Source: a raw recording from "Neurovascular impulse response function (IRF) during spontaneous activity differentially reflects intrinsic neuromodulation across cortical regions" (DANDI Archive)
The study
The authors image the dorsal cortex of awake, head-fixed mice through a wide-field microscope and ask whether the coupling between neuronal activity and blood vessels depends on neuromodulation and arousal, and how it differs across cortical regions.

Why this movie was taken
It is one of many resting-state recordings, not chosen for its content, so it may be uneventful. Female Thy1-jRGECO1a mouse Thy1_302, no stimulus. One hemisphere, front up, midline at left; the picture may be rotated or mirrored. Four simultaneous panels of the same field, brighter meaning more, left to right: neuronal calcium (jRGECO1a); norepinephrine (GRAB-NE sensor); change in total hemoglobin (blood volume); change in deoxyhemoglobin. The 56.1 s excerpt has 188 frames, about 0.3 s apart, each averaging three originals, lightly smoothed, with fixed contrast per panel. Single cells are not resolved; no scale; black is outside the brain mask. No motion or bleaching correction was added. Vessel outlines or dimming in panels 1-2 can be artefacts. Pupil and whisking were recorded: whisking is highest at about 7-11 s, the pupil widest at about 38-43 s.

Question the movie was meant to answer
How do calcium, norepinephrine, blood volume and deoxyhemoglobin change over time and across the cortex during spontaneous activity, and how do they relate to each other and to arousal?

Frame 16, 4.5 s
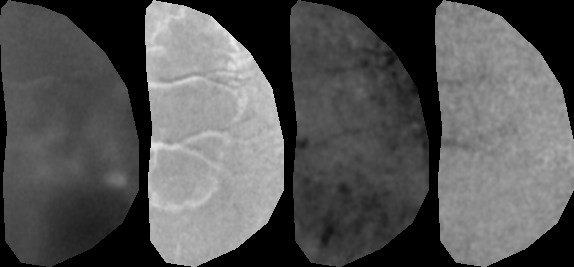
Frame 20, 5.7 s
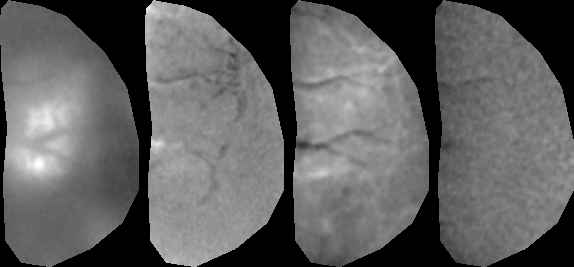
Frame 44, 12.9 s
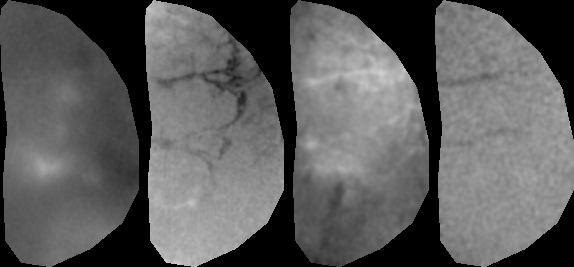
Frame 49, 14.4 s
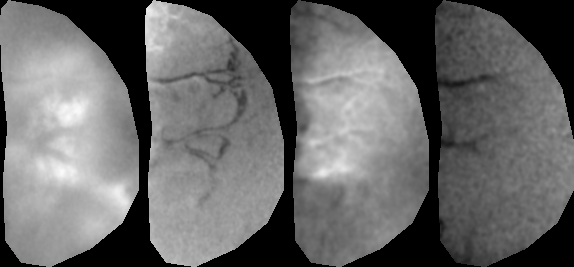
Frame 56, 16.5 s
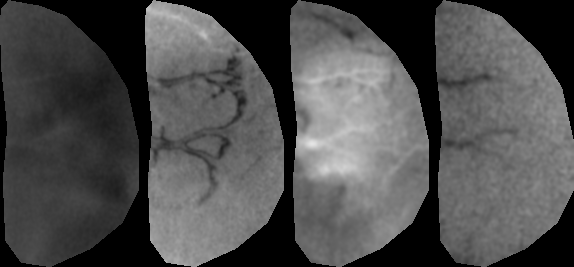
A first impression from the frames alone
Looping vessels flip polarity in GRAB-NE without a matching loop in either hemoglobin panel. Seen: a posterior-medial ring and a second loop in front of it are bright in GRAB-NE at 4.8, 30.9, 42.0 and 53.7-54.3 s and dark at 6.3, 15.9, 19.2, 36.3 and 45.0 s. I cannot find the same ring in total hemoglobin or deoxyhemoglobin at those times, where midline veins and lateral arterial branches dominate. At 30.9 and 43.2 s the loops are bright while the midline vein stays dark in the same GRAB-NE image, so two vessel classes behave differently. The notes call this absorption, but absorption alone should put a loop in the hemoglobin map too. Inference: the loops may be thin arteries whose diameter the GRAB-NE light senses better than the two-wavelength hemoglobin estimate. Wavelength-dependent path length, incomplete or excessive hemodynamic correction, or a real perivascular signal (fluid-space width, sensor near vessel walls) are alternatives. If the loops are arteries, they give an arteriolar readout in a channel meant for norepinephrine.

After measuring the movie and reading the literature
Vessel-like rings in norepinephrine images are probably not vessels
Rings that look like looping vessels in the norepinephrine images darken when brain blood volume rises and brighten when it falls, but the clearest ring is missing from another recording of what appears to be the same brain, so they are more likely a boundary under the glass window than arteries.

What cannot be tested comes first: no raw images, depth images or sensor-dead control are available, so the cause of these rings is inferred.

The rings themselves are real. In the norepinephrine panel a posterior-medial ring swings by about ±1 % around its surroundings, with the reader's polarity in 10 of 10 frames measured. The same outline placed at 200 other positions rarely varies that much (99th percentile 0.215 % against 0.475 %), and in haemoglobin and calcium the ring is at background. The match is less clean for the second loop and the triangle, which carry some haemoglobin contrast.

The reader suggested thin arteries. Arteries here darken the sensor panel by 0.59 % per uM of local haemoglobin; by that rule the ring should show 0.81 uM of contrast, and shows 0.046. Any mix of both haemoglobin signals explains 20 % of ring variance, against 86 % for arteries. Undoing a modelled correction leaves the ring unchanged.

The ring instead follows blood volume of the whole field: r = -0.89 without lag, and -0.92 with the unchanged mask in the other movie of this mouse. In 6 of 6 movies, removing local haemoglobin leaves ring or patch borders in both halves of the recording. This is not uniformly clean: border masks in three other movies still correlated with their own haemoglobin.

The strongest evidence rests on one recording. Movie 16124034 carries another mouse's label, but its vessels lie on those of the main movie (r = 0.91; three other movies 0.43-0.66), so I infer the same brain. The posterior ring is absent there even when the mask is moved by up to 8 pixels, while the vessels remain. A different closed border appears between the midline veins; its lateral side lies near the old second loop, so some of the pattern persists.

I favour, at about 60 %, a border under the glass (fluid film, contact patch or membrane) whose green light changes as the brain surface swells. Its absence from calcium counts against simple refraction. Norepinephrine in meningeal cells remains possible: mean norepinephrine predicts the ring nearly as well as blood volume (R2 0.71 against 0.77) and the second loop slightly better, and the two are anticorrelated (r = -0.80).

The nearest paper I opened, PMC12119086, shows blood-driven false signals in GRAB sensors. What I did not find in print is closed borders without local blood signal that differ between recordings. The study's own paper was not found. The practical lesson is modest: mask these borders in norepinephrine maps and do not read them as arteries.

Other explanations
1) Thin pial arteries sensed better by GRAB light (the reader's idea): about 5 %. Known arteries appear in both panels; the ring has about 1/18 of the HbT contrast expected at arterial gain and is missing where the same vessels remain. The triangle (R2 0.46 on own haemoglobin) may partly include a vessel.
2) Real norepinephrine or sensor in meningeal/perivascular cells: about 15 %. NE and HbT are collinear (r -0.80 main, -0.84 in 16124039, -0.63 in 16124034), so these movies cannot separate them; a sensor-dead control is missing.
3) Wrong haemodynamic correction as sole cause: about 5 %. It is computed per pixel from haemoglobin; its modelled contrast at the ring is 0.019 %, and undoing it leaves SD 0.474. Extinctions and path lengths are assumed, and a locally wrong path length is not excluded where fluid thickness varies.
4) In-plane shift: under 3 % for the rings (R2 0.01); it does make paired outlines along veins.
5) New blood-filled meningeal vessels: about 5 %; no haemoglobin signal at the main ring. Unassigned: about 10 %.

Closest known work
Nearest: PMC12119086 (passages opened). GFP and GRAB signals in cortex contain large vessel-driven changes, including much of the GRAB-NE1m response, attributed to blood occluding light. Same: blood-driven false sensor signal. Left as new: closed borders with no local blood signal, which differ between recordings.
PMC11177117 (passages opened): closely matching imaging system with split curved-glass windows and Hb-based correction. No ring signal in the passages read.
PMC7441569 (passages opened): arteriole dilation deforms soft brain and exchanges fluid with the subarachnoid space; a plausible drive, but simulations and two-photon, no wide-field rings.
PMC10912766 (passages opened): gaps under windows allow dura regrowth and cells adhere to the inner surface; no link to blood volume.
PMC12927245 (abstract opening only): perivascular space against vessel dilation.

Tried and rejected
Saturation and scaling. In-plane shift (R2 0.01). Placement null, 200 masks. Circular-shift tests. Any mix of HbT and HbR (R2 0.20). Undoing the correction (no change). Alignment error as the reason for the missing ring: +-8 px search does not recover it. Split-half selection to remove circularity. Pupil: r 0.23 with the ring over 25 bins, no clear link.
Processing: display contrast is fixed per panel, and smoothing is 1 px (NE) against 1.5 px (HbT), too little difference to hide a band several pixels wide (inference). Three-frame averaging limits lag to 0.3 s and cannot draw a stationary ring. Excerpts were drawn partly by pupil variability, but the ring appears in both halves of both recordings labelled with this mouse.
Artery gain in 16124034 is -1.00 inside the border against -0.71/-0.69 %/uM outside: one recording, few segments, suggestive only.

